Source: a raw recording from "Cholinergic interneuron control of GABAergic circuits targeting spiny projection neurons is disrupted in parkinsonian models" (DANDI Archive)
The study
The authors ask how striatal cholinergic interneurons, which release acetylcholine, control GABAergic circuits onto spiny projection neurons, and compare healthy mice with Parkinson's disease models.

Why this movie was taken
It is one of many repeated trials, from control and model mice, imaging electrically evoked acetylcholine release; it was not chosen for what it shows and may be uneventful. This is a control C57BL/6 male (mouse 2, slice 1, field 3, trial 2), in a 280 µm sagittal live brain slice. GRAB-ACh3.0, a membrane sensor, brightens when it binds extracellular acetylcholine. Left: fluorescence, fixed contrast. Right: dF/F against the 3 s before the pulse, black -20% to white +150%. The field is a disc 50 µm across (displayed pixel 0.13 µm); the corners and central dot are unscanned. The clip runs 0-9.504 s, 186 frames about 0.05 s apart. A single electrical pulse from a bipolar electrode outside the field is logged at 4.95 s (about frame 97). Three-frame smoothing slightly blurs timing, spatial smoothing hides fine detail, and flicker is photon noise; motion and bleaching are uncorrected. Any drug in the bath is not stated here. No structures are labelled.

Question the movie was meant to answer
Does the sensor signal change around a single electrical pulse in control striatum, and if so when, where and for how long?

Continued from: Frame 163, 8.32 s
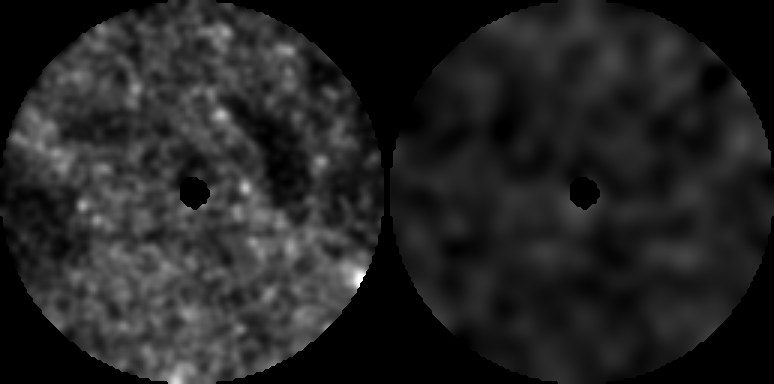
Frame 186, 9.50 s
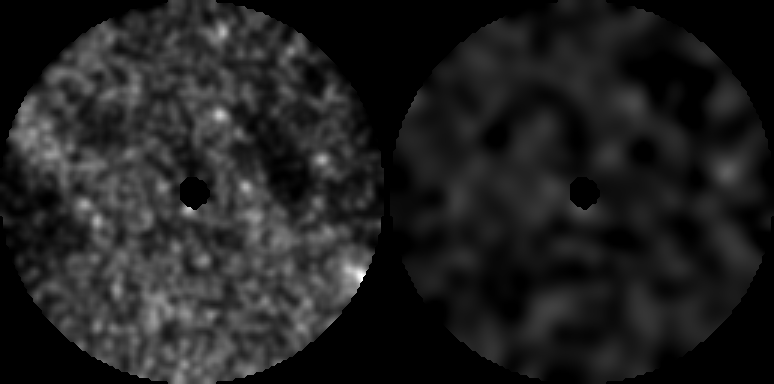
The striatal neuropil stays close to its resting acetylcholine level to the end of the recording, about 4.6 s after the pulse, with no rebound release or sustained dip. Average dF/F ends about 3% below zero, continuing the slow decline that began before the pulse and is probably bleaching. The coarser mottling at 9.50 s, including a low patch beyond the elongated sensor-poor area and a brighter one near the field's edge, is absent at 9.30 s. The last frame probably has fewer neighbours to smooth it, so noise is the simplest reading. The two spots at the large sensor-poor area's border persist to the end, as expected for fixed structures.

In this control trial, then, one pulse was accompanied by one field-wide sensor rise, peaking within about 0.1 s and gone by about 0.7 s. Near-synchronous release from dense cholinergic axons, then rapid clearance, probably explains it. Whether the axons fired directly or through other inputs, and what ended release, remains untested here.

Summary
Striatal cholinergic interneurons are sparse, but their axons branch densely through the neuropil. In striatum generally, the acetylcholine they release acts on nicotinic and muscarinic receptors until diffusion and acetylcholinesterase clear it. Here GRAB-ACh3.0 on unresolved neuropil membranes reported that cycle once. From 0 to about 4.8 s the field showed no release event, only shifting mottling that photon noise can explain and a slow decline of about 5% that is probably bleaching; a steady tone would be invisible in dF/F. Around the logged pulse the neuropil brightened: near the centre first at 4.88-4.93 s, then field-wide to a typical +53 to +57% at 4.98-5.03 s. The centre-first onset recurs in other control fields and fits the scan reaching the rim just before the pulse, so it is not evidence of spread. Many axonal sites probably released nearly synchronously. The signal then fell by about a quarter per frame, losting over half its size by 5.19 s, keeping about a quarter at 5.29 s and nearing baseline by about 5.65 s. No second burst, rebound or sustained dip appeared through 9.50 s; only the slow decline continued.

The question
Yes, clearly for a field-wide change; partly for its exact onset and fine spatial pattern. The rise appears at 4.88-4.93 s, peaks at 4.98-5.03 s, falls from 5.09 s and is gone by about 5.65-5.7 s, lasting roughly 0.7 s. It covers most neuropil, strongest at the lower end of the elongated sensor-poor area and nearby at the field's edge, where it exceeds about +100%, and weakest in and around sensor-poor tissue. Frames before the pulse and from 5.86 to 9.50 s show no comparable event. The apparent pre-pulse rise is explained by smoothing: undone, it falls entirely within the scan that spans the pulse. The same timing in other control recordings makes evoked release very likely, though no unstimulated trial was compared.

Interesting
1. The field signal decayed with a time constant near 0.19 s. In four other control fields it was about 0.2 to 0.4 s. An acetylcholinesterase inhibitor prolongs such signals in other striatal slices (PMC13449880), while modelling gives diffusion the larger part near release sites (PMC8878708). I am confident of the speed, less of the cause. Unsmoothed repeats with an acetylcholinesterase inhibitor, and measured sensor off-rate at slice temperature, would test it.

2. Neuropil at the lower end of the elongated sensor-poor area exceeded about +100%, then decayed much like the rest. It could lie near denser cholinergic release sites, or carry more responsive sensor. Confidence is low to moderate. Repeat trials, saturating acetylcholine and later ChAT staining of the same field could separate these.

3. Several of the brightest compact spots barely brightened as surrounding neuropil rose by half. They may be autofluorescent granules or internal sensor that acetylcholine cannot reach. Confidence is moderate that they did not respond, low on identity. Saturating acetylcholine and imaging at an autofluorescence wavelength would test it.

